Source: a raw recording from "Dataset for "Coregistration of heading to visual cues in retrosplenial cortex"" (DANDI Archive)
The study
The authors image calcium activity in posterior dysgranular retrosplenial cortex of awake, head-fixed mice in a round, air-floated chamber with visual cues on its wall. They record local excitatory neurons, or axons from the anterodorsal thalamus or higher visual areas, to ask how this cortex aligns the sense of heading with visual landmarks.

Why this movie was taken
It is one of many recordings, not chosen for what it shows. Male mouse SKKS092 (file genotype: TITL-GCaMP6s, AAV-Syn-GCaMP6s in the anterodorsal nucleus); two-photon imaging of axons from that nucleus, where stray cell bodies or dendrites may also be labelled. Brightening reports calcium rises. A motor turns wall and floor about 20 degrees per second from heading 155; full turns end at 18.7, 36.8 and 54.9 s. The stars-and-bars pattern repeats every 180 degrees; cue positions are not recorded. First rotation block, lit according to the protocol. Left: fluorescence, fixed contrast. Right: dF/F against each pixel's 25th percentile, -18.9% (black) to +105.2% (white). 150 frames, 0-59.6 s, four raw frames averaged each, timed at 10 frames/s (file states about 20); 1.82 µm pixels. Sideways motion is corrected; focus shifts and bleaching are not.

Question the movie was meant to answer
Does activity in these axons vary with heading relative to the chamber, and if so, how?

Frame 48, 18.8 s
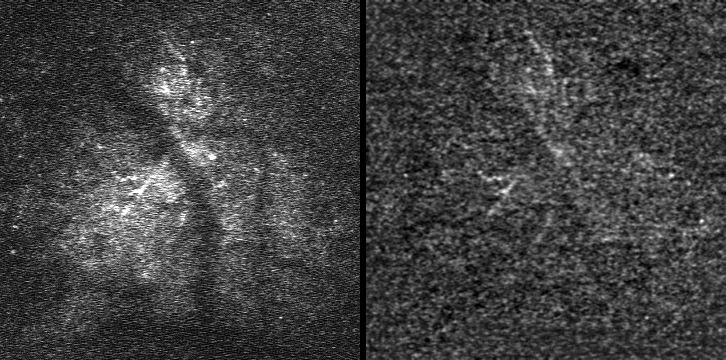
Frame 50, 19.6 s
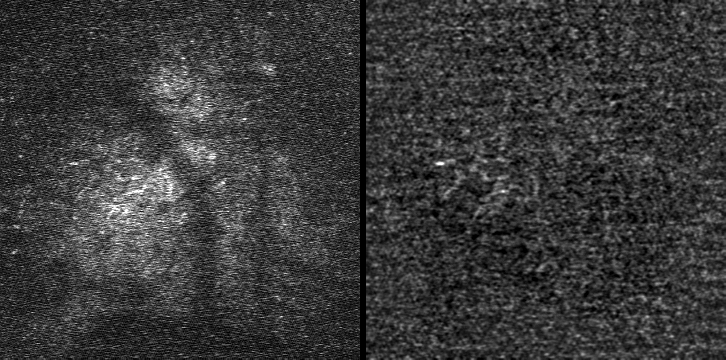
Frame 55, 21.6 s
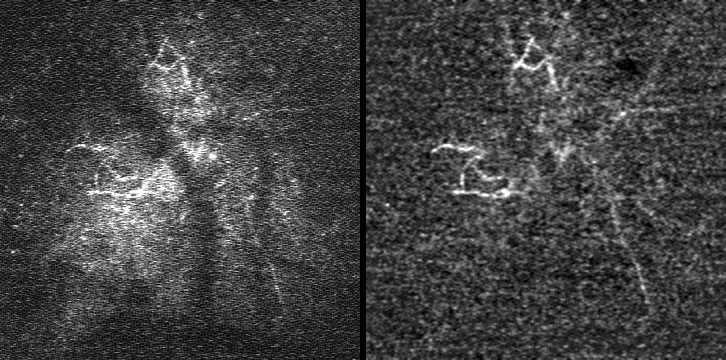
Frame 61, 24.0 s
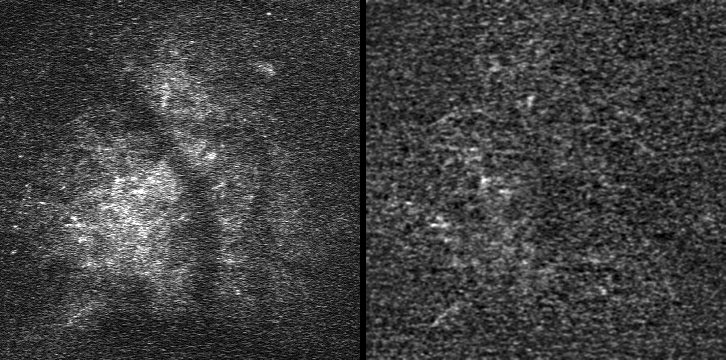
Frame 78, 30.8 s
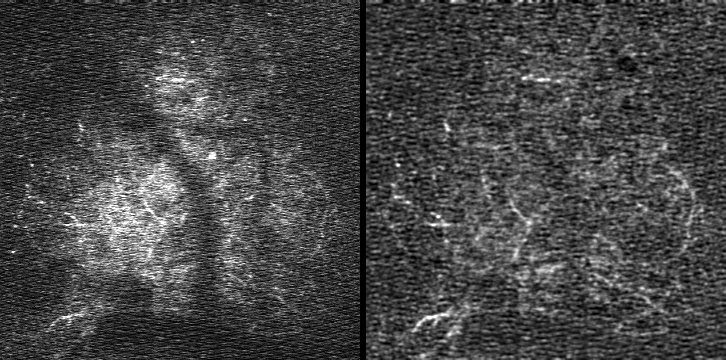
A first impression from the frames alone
The left-centre fork lights near the end of each of the three turns, which makes it the best candidate for loose once-per-turn modulation. Seen: the fork appears from 17.6 s (traces remain to about 24 s), at 35.2-36.0 s with a second showing at 38.0-40.8 s, and at about 50-52 s. Full turns end at 18.7, 36.8 and 54.9 s, so its appearances gather around the turn boundary. I noted none in the middle part of any turn. The notes compared exact spacings (two-thirds of a turn from 38.0 s) and set it aside. Broad tuning, or a preferred heading that slips relative to the chamber, would tolerate such scatter. Inference: a thalamic axon weakly anchored to the chamber could do this. Caution: the process was picked after viewing, there are only three turns, and the quiet tissue looks alike at several of these times, so a returning plane remains a strong rival.

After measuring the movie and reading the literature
Flickering fibre shows no proven link to turning
A small forked fibre in a mouse's navigation cortex really lights up in four peaks during three chamber turns, but it was dark on one of four passes through headings where it was bright on two others, so this minute of film does not show that it follows direction.

The decisive tests, the fork's heading tuning in later rotation blocks and an independent depth measurement, could not be run: the clip holds 600 of 7550 raw frames, three turns. The tests that could be run did not support the claim.

Anterodorsal thalamic axons carry a compass signal, so some should light once per turn. The first reader proposed a small fork left of the central vessel as the best candidate. The fork is genuine. Its two limbs, measured separately in raw fluorescence, rise and fall together (r=0.87), stay at baseline for 16 s, then reach 72-88 units in four peaks at 17.2-24.4, 34.8-36.4, 37.6-41.6 and 49.6-53.2 s. Averaging four frames and rigid alignment cannot make a fixed two-limb shape; excerpting three turns can readily make an apparent once-per-turn rhythm.

The link to turning is weak. Headings 155-242 were passed four times: dark once (9), bright twice (64, 65), intermediate once (30). In favour, heading 125-155 is lit in 3 of 3 turns, but shuffled turns do as well with p=0.30. Reliability is 0.23 (p=0.20), vector length p=0.10, and 13 of 76 other regions are more reliable. Only 4 of 80 regions pass p<0.05, as chance predicts.

The limits matter. Simulated axons firmly tied to the chamber are always detected, but power falls to 0.61 with 40 degrees of slip per turn and 0.34 with 60. A firmly tuned fork is therefore unlikely; a loosely tuned one is neither shown nor excluded. A slipping compass should carry other axons with it. Population patterns recur with the fork above chance only through two regions that may be its own branches; without them, p=0.69 over 64 regions. As most regions fire once, this test is weak.

A returning focal plane also stays open. Whole-field measures predict the fork in held-out blocks (r=0.61, null 95% 0.55), although quiet tissue alone does not, and those measures may contain neural activity. 

The same-mouse movie shows the same vessels but not the fork (0 of 1 testable).

The source paper reports unimodal heading tuning of these axons over many turns, and slip during head-fixed rotation is published in rats (PMC9770022). Nothing secure is left as new. My reading, at about 50%, is one intermittently active process, noticed because it recurred; slip about 25%, focus about 20%. Cause and cell identity are untested.

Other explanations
(a) Head-direction axon with a slipping preferred heading (the first reader's reading). For: as listed above; slip is published. Against: no activity at 0-5 s; bout centroids about 20.7, 38 and 51.3 s need about 100 degrees of shift within one turn; the population does not recur with it (pattern correlation -0.14, null median -0.13, p=0.69, 64 regions, after dropping the fork area and 2 co-lighting regions). Before dropping those 2 it was -0.01, above the null 95th percentile of -0.05, which favours this rival unless they are branches of the same axon; that is not established. The population test is weak, since most regions fire once. About 0.25.
(b) Focus shift or returning plane. For: whole-field covariates (bright spot, static body, 4 quiet-tissue components, global mean) predict the fork in held-out blocks, r=0.61, R2=0.24, above the time-shifted 95th percentile of 0.55; in-sample R2 0.69 against 0.59, static body r=-0.44 with the fork. These covariates can also contain neural activity, so this is not clean proof. Against: quiet-tissue components alone fail held out (R2 -0.69; r 0.45, at the null 95th percentile of 0.45); residual fork signal stays positive in all 4 peaks (+23,+10,+5,+20), though small in the third; static spot and body take no consistent level in the peaks; global mean r about -0.05. Not excluded; about 0.2, and it may shape amplitude.
(c) Visual response to the 180-degree pattern: second harmonic 0.026. About 0.02.
(d) Noise or display: excluded by the raw panel and two-limb agreement; <0.01.

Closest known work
Nearest for the claim: PMC10082791 (opened), same preparation and dataset; unimodal heading tuning of ADN axons. Differs: many turns and selected axons; the fork over 3 turns fails a turn-reliability test modelled on theirs. 
Nearest for slip: PMC9770022 (passages opened): rat ADN head-direction cells lose directionality in rotation, and in head-fixed rats preferred directions slip progressively (speed underestimated by about 3.5-5 deg/s, in light too), pairs mostly coherent. Differs: whole animal turned at about 186 deg/s, single units. 
PMC10932540 (passages opened): coordinated ADn and RSC drift in darkness. PMC10060160 (passages opened): ADN drift and reorientation in freely moving mice. PMC9485117 (title and abstract only). 
Left as new: nothing secure.

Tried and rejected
NMF: mostly single bouts, no turn-locked component. Population recurrence at one-turn lag: -0.074 against null 95% -0.052. Recurrence of the population with the fork: carried by two regions (195,156 and 184,69), gone without them; whether they are branches of the same axon is unknown. Turn cuts from 4 s on (r 0.60-0.90, two turns only): discard the contradictory start of the clip, so not accepted as evidence. My first draft dismissed the depth rival on quiet-tissue components alone; the fuller held-out test went the other way, so its probability was raised. My first draft also said 20% of regions exceeded the fork while counting its own fragments; corrected to 13 of 76. Tests that could not be run: later rotation blocks, dark blocks, independent depth measurement. Script error on an import, rerun.

